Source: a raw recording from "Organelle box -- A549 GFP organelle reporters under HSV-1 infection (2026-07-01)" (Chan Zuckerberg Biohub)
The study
Live A549 human lung adenocarcinoma cells, each well carrying one GFP-tagged organelle marker, are left uninfected or infected with mCherry-tagged herpes simplex virus 1 (HSV-1) at MOI 3 and imaged by spinning-disk confocal every 3 hours.

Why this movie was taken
It is one of 16 fields of infected well B2 with this marker; 9 fields of well A2 are the uninfected control. The collection pairs organelle reporters with label-free, DNA and virus images; this field was not chosen for what it shows. Top left: GFP-tagged H2BC21, marking chromatin (maximum projection, perhaps not the cells' whole depth). Top right: label-free phase, one plane. Bottom left: viral mCherry, which fills infected cells, one plane. Bottom right: Hoechst (DNA), one plane. Seven frames, at 0, 3, 6, 9, 12, 15 and 18 h after virus was added; 0.351 µm per pixel. Contrast is fixed, with gamma 0.7, and the brightest parts can saturate. Bleaching, drift and focus are uncorrected. Cells can move, divide or detach unseen between frames, and fields of one well may overlap and are not independent replicates.

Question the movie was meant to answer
Do chromatin, nuclei, cell shape and the viral mCherry signal change over 18 h after HSV-1 is added, and if so when and in which cells?

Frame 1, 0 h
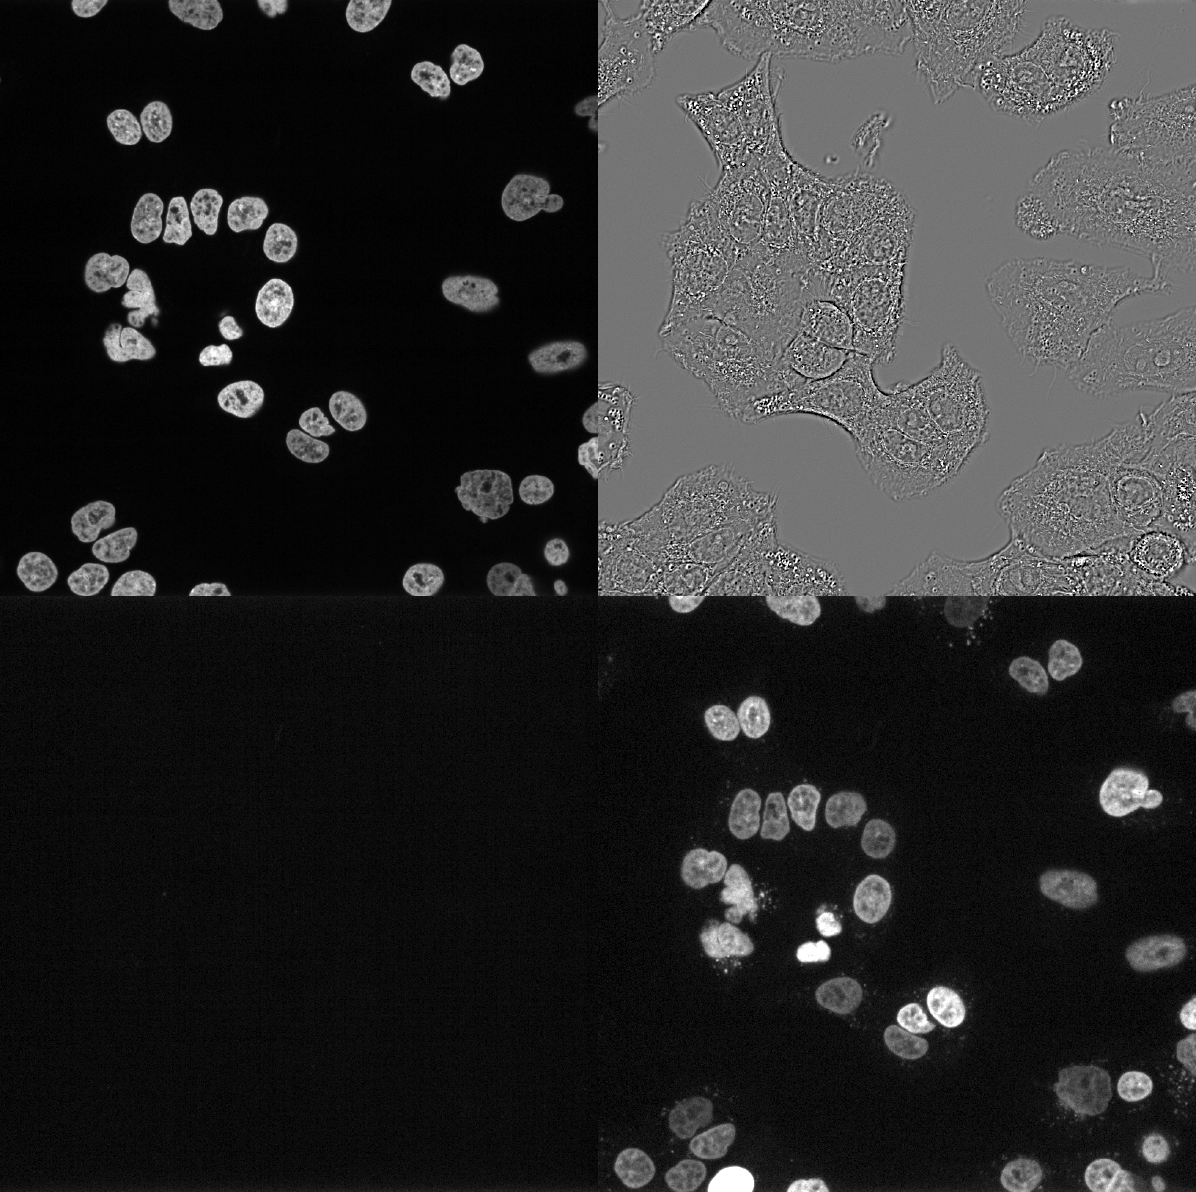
These A549 cells are lung adenocarcinoma epithelium, growing as flat, adherent islands with a few cells more isolated. Inside each nucleus, H2BC21-GFP is built into nucleosomes, so it maps how the host DNA is packed. HSV-1 targets this compartment: in other work, capsids dock at nuclear pores and release their genomes, viral genes switch on in a cascade, and replication compartments grow and push host chromatin toward the nuclear edge. At MOI 3, about 95% of cells would receive at least one infectious particle if particles landed at random, so the movie tests when, and how uniformly, cells produce mCherry and remodel their nuclei.

At 0 h the cells look like an uninfected baseline. No cell shows mCherry above background, as expected before viral gene expression. H2B and Hoechst agree on finely textured chromatin filling most nuclei, interrupted by dark nucleoli, and the cells are well spread. Inside the central island, two rounded neighbours with small, dense, bright nuclei are probably daughters of a recent division, though dying cells could look similar. Several nuclei are already lobed, blebbed or accompanied by a small satellite body, probably reflecting the line's unstable genome, so irregular shape alone cannot later be credited to virus. Hoechst also varies greatly between cells, perhaps through uneven uptake or efflux.

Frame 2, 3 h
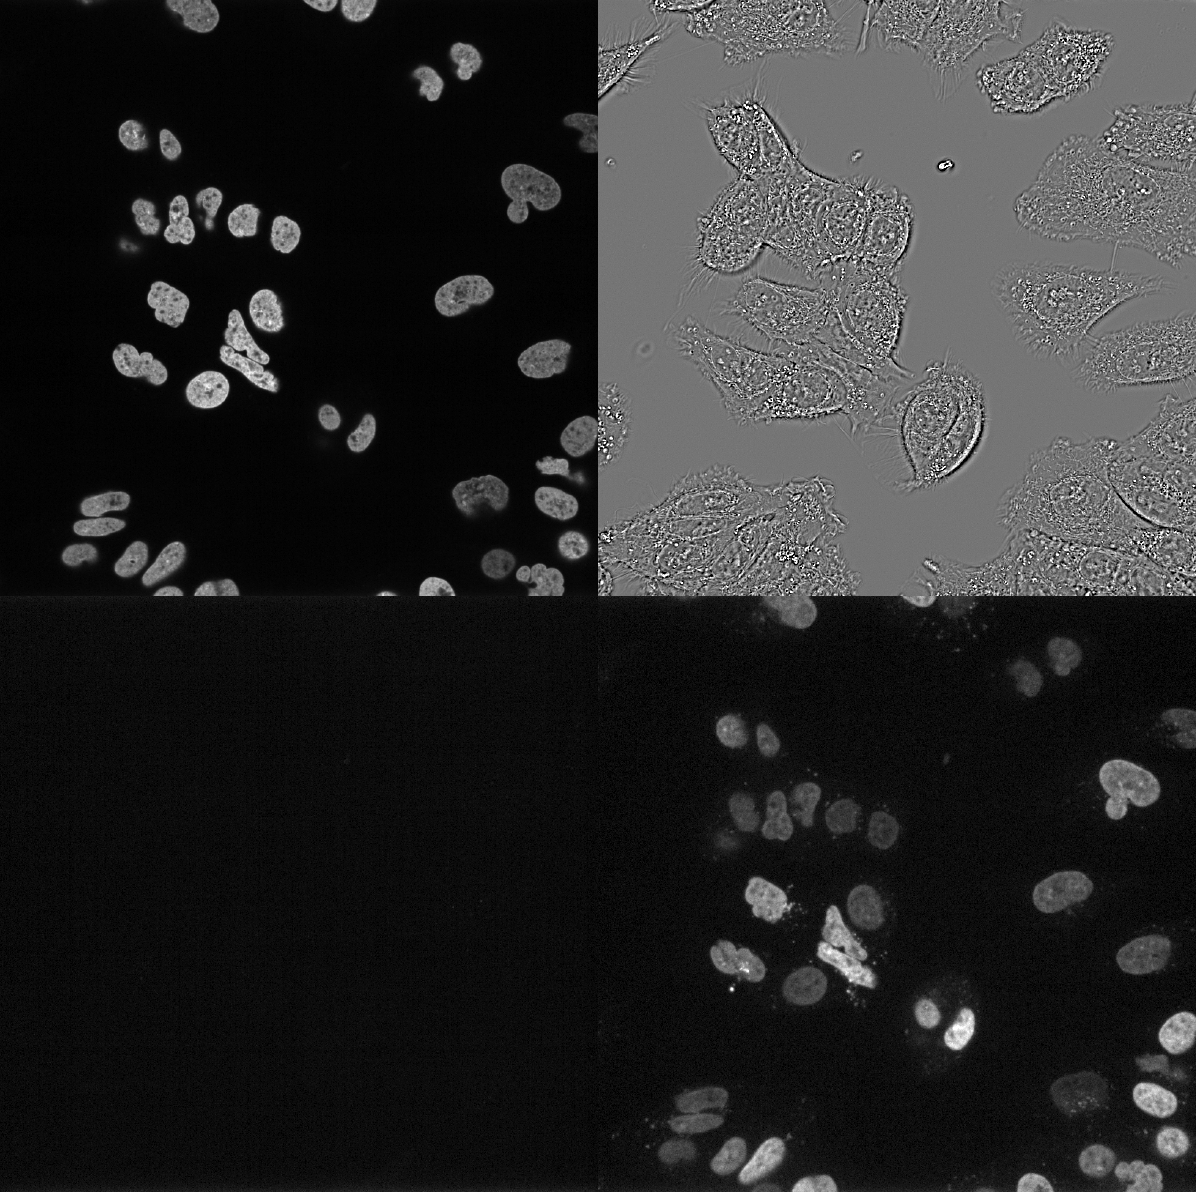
The cells are contracting before almost any of them makes detectable mCherry; only one cell at the field's lower edge is perhaps just above background. The central island loosens: gaps open between neighbours, margins draw in and leave thin, spiky retraction fibres, and the three-nucleus group at its lower end rounds into a compact cluster with only two nuclei still in focus. Many nuclei are now narrower, notched or lobed, and the median imaged nuclear area falls by about a third, probably because less-spread cells with altered cytoskeletal tension no longer hold them flat. In several, the broad dark nucleolar areas give way to smaller, rounder H2B-poor holes. These could be reorganised nucleoli or very early viral compartments, but H2B alone cannot distinguish them, and chromatin has not been pushed to the nuclear edge.

Three uninfected fields show no such contraction over the same 3 h: their nuclei keep their size and the cells keep spreading. That ties it to the infected well, so entry signalling or early viral proteins are likely, although an effect of the inoculum itself is not excluded. Absent mCherry does not exclude infection, since the reporter must be expressed and mature.

The two small, dense nuclei have apparently become elongated neighbours about twice as large, supporting recent daughters re-expanding their chromatin rather than dying cells.

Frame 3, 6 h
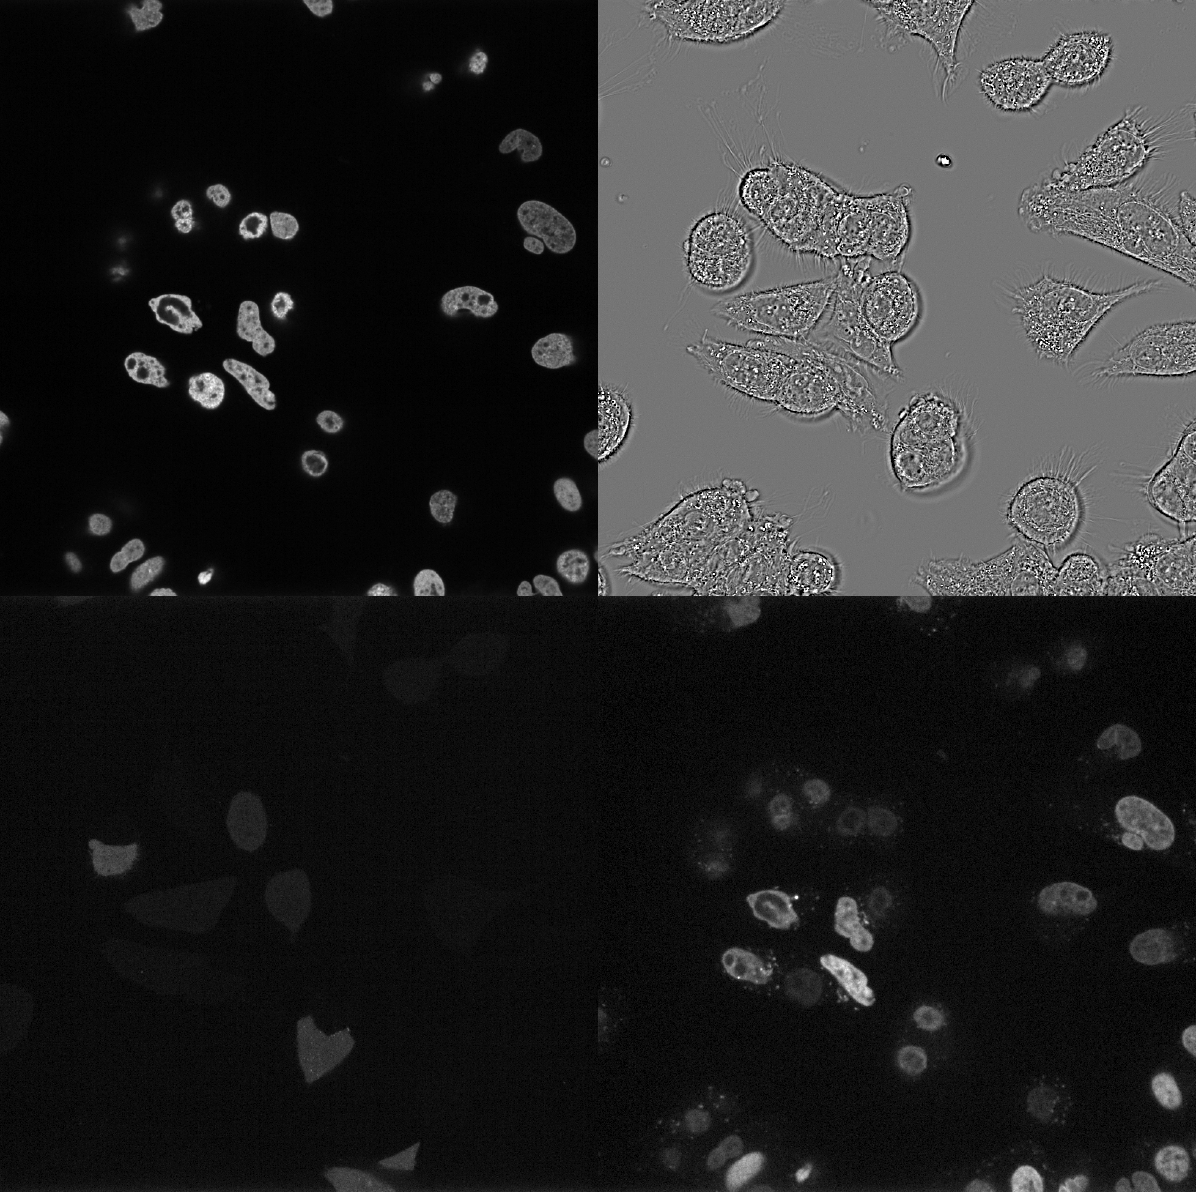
Infection has now reached the stage where viral genes are being expressed and host chromatin is being displaced. About a dozen cells make detectable mCherry at widely differing levels, while others remain dark, so cells enter the programme unevenly even at MOI 3. In several mCherry-positive cells, such as those of the central island and the compact pair below it, H2B has retreated to a rim around one large or a few rounded cavities. Hoechst is also weak there, so host DNA has moved with its histones. These are probably viral replication compartments, although no label identifies viral DNA. One of these nuclei had only small holes at 3 h, consistent with growth or fusion of early compartments; similar holes persist in neighbours without clear mCherry, so they remain ambiguous.

Contraction has progressed: many cells round up on retraction fibres and their nuclei shrink. Some rounded cells show only blurred nuclei, probably raised beyond the imaged depth rather than losing chromatin. Spread, mCherry-dark cells mostly keep evenly textured chromatin.

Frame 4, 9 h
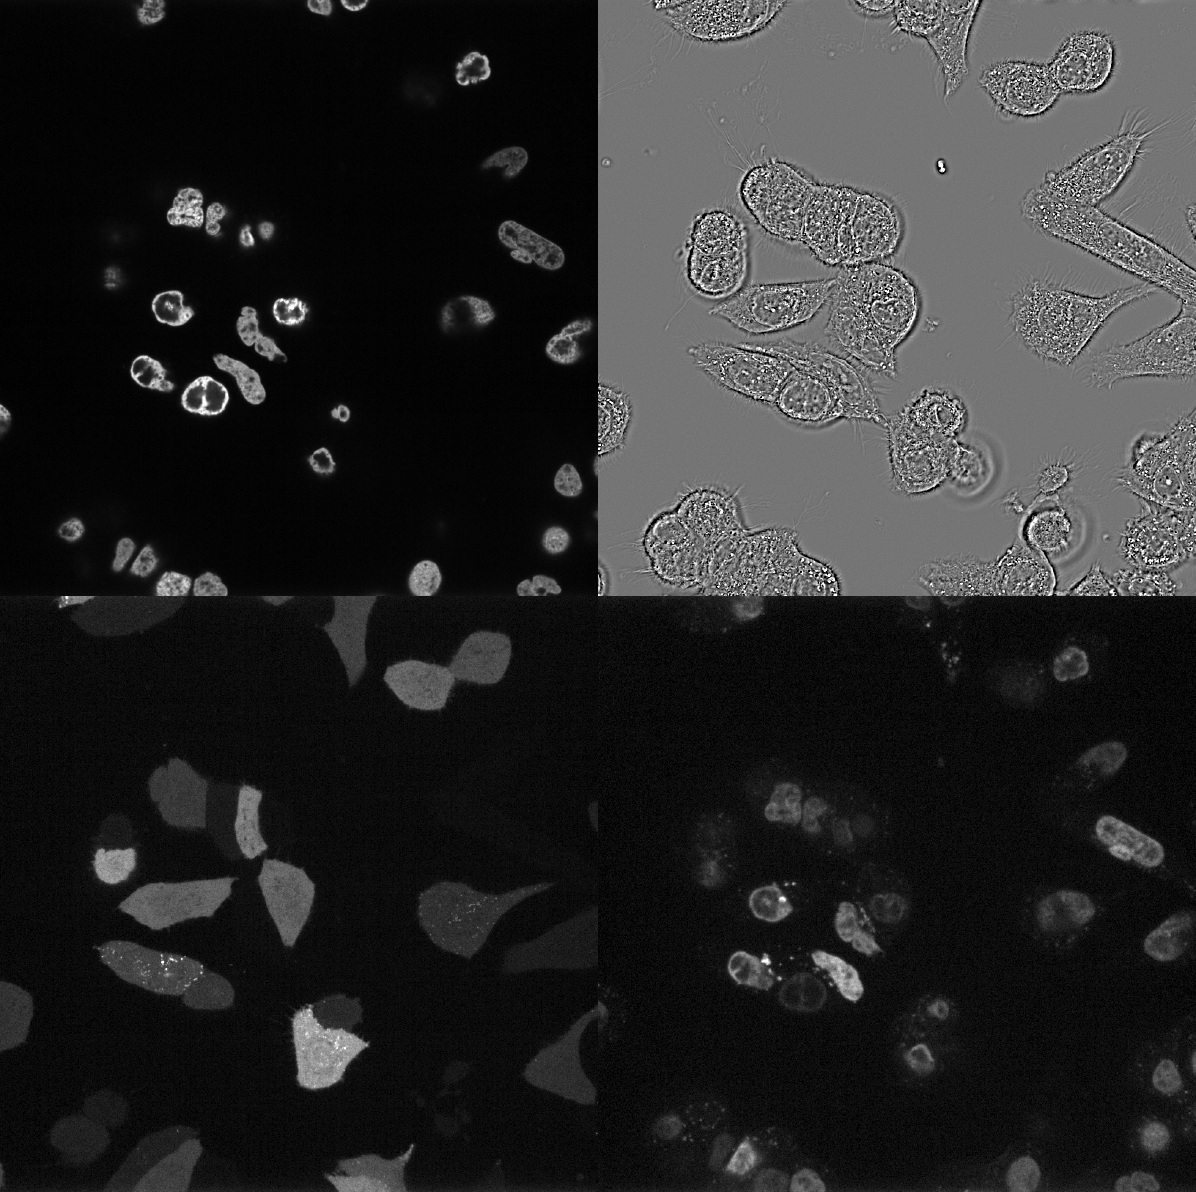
Viral gene expression is now widespread. Most cells in view contain mCherry, and those positive at 6 h are much brighter, yet adjacent cells still differ several-fold, so infection remains asynchronous. In other work the onset of HSV-1 expression varied between cells by more than 3 h under a common protocol [PMC5671993]. Host chromatin displacement is advancing too. In the central island, a rounded nucleus that had only scattered H2B holes at 6 h now has two large cavities divided by a chromatin bridge and a thick rim, and its cell has become clearly mCherry-positive. This supports reading some of those earlier holes as compartments that grew and fused. Two elongated island nuclei whose cells lack clear mCherry remain filled and textured.

Several positive cells have gained mCherry puncta. These may be lysosomes retaining acid-resistant mCherry, or aggregates; they need not be virions.

Contraction does not track mCherry closely: two mCherry-dark cells at the island's far side narrow, along with their nuclei. Adhesion is also failing in places. One rounded, nearly mCherry-dark cell has pulled up beside small fragments that stay anchored by fibres, and its nucleus has left the imaged depth; it may be lifting off or dying. A blurred, rounded body, probably a third neighbour, hangs off the compact pair above the focal plane.

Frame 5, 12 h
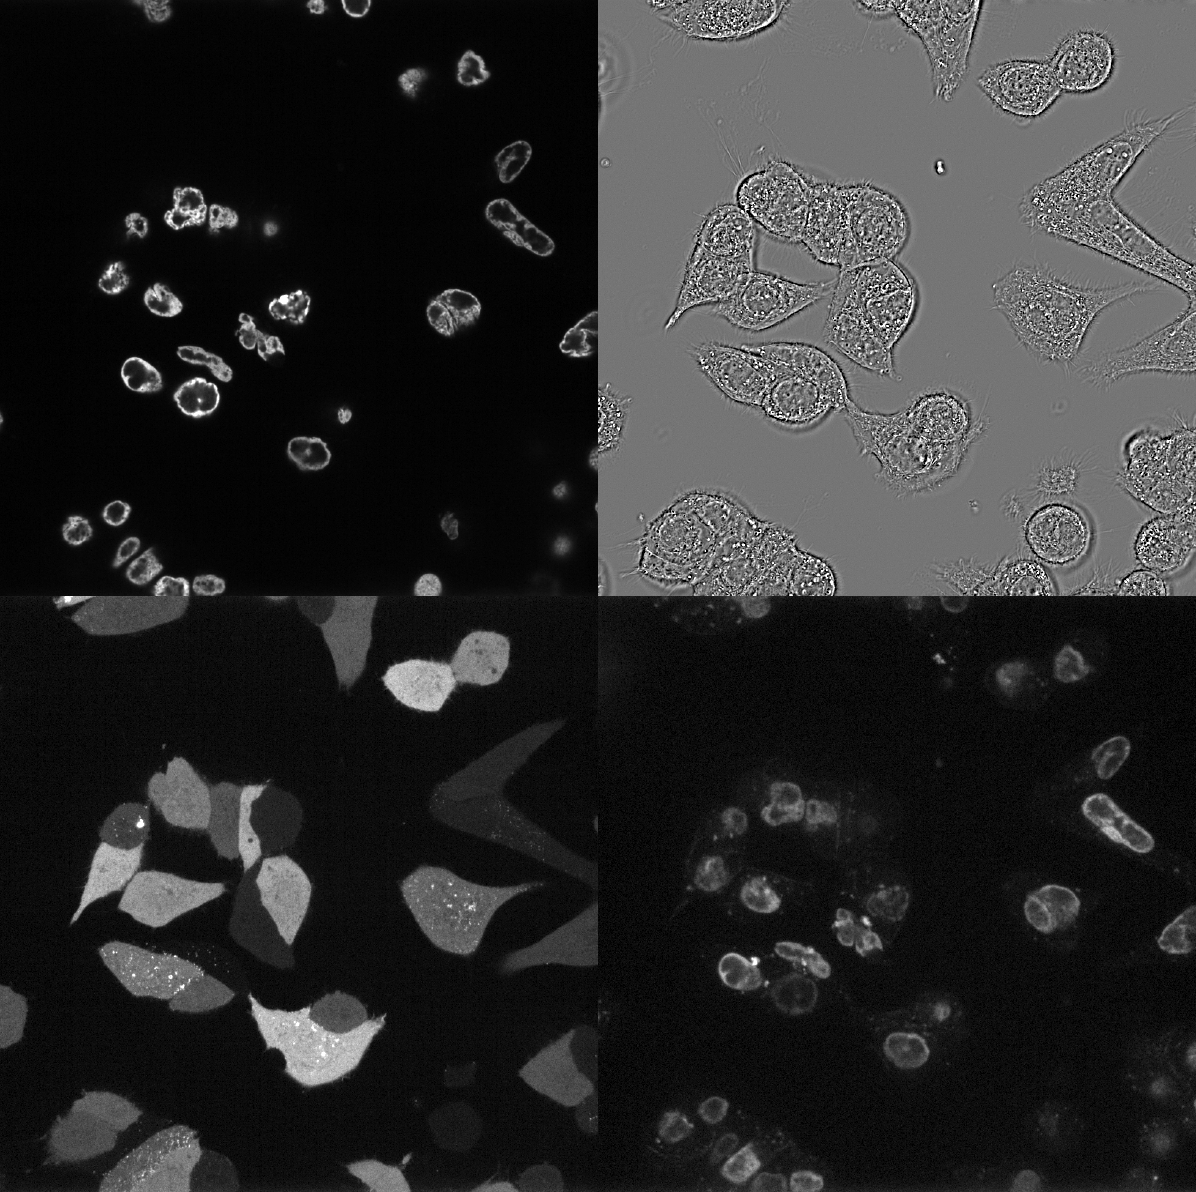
Host chromatin displacement now reaches cells with little mCherry. The elongated cells beyond the island had filled, textured nuclei at 9 h, and these are now H2B rims around hollow interiors, matched by Hoechst, though their mCherry, newly clear, is only about a tenth to a quarter of that in bright cells. The two elongated island nuclei have also developed cavities, one becoming strongly lobed. Reporter brightness is therefore a poor guide to nuclear stage, perhaps because mCherry accumulates and matures slowly. One mCherry-dark cell at the lower edge keeps a filled nucleus.

In the island nucleus that had two cavities, the chromatin bridge is gone, leaving one large space with a small central H2B spot. This supports compartment fusion, as seen by live imaging of labelled HSV-1 compartments in other cells [PMC6832731].

Contraction is partly reversing: the brightest cell of the compact pair spreads as its imaged nuclear area roughly doubles, and a rounded cell beside the island extends a tapered process. The cell that had shrunk beside fragments is larger and intact, with faint mCherry and a dim nucleus, which argues against death. Rounding is thus not simply a path to death. The blurred body that hung off the compact pair is gone, however, so one rounded cell has probably detached.

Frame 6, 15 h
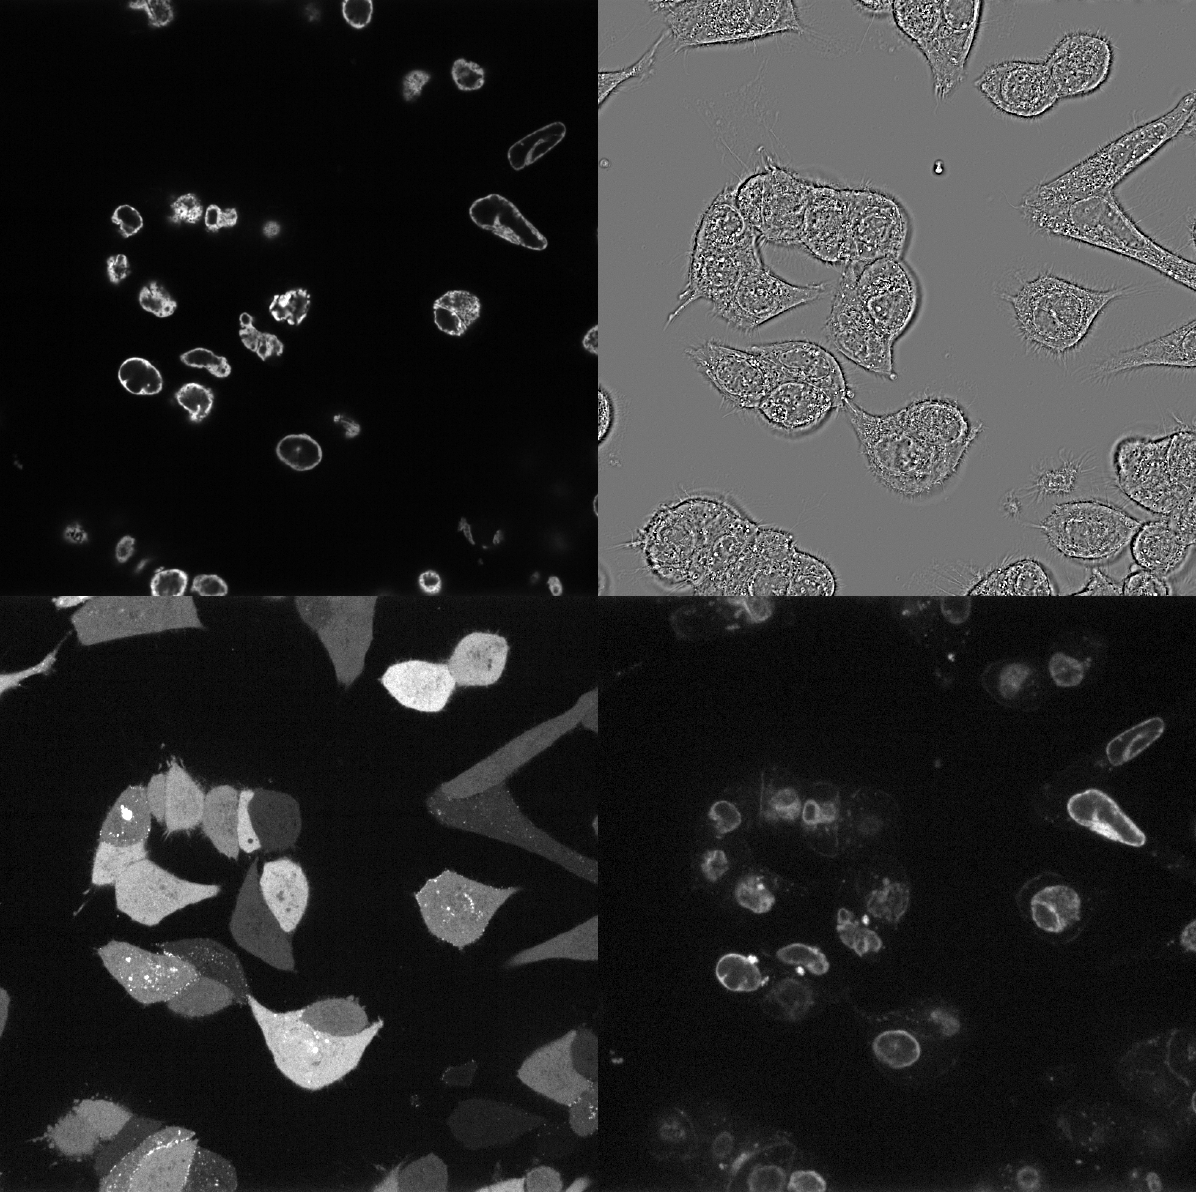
Late infection is pulling in the laggards while early-infected cells hold together. The last clearly filled nucleus, at the lower edge, has hollowed to an H2B ring as its cell gained mCherry. The nearly dark island cell, which already held a few puncta, now fills with mCherry to about five times its earlier level, and one of the two elongated cells beyond the island has brightened more than its neighbour. Already bright cells still gain, but proportionally less, by roughly 10–40%, as expected if synthesis slows or stays steady on top of a large pool.

In both elongated cells the nuclei are larger, by about a fifth or more in imaged area, with thinner H2B rims and fewer internal strands, matched by Hoechst. This fits replication compartments still expanding and pressing host chromatin outward; in Vero cells, nuclear volume likewise rises by 12 h [PMC6832731]. The outcome varies, though: the island nucleus with a central spot has become smaller and irregular, and the isolated cell between keeps its cavities separated by chromatin, so fusion is not universal.

The shrunken cell has spread further, despite a dim, broken nuclear signal. The island's aggregate-bearing cell has also enlarged, its aggregate growing. No cell clearly lyses.

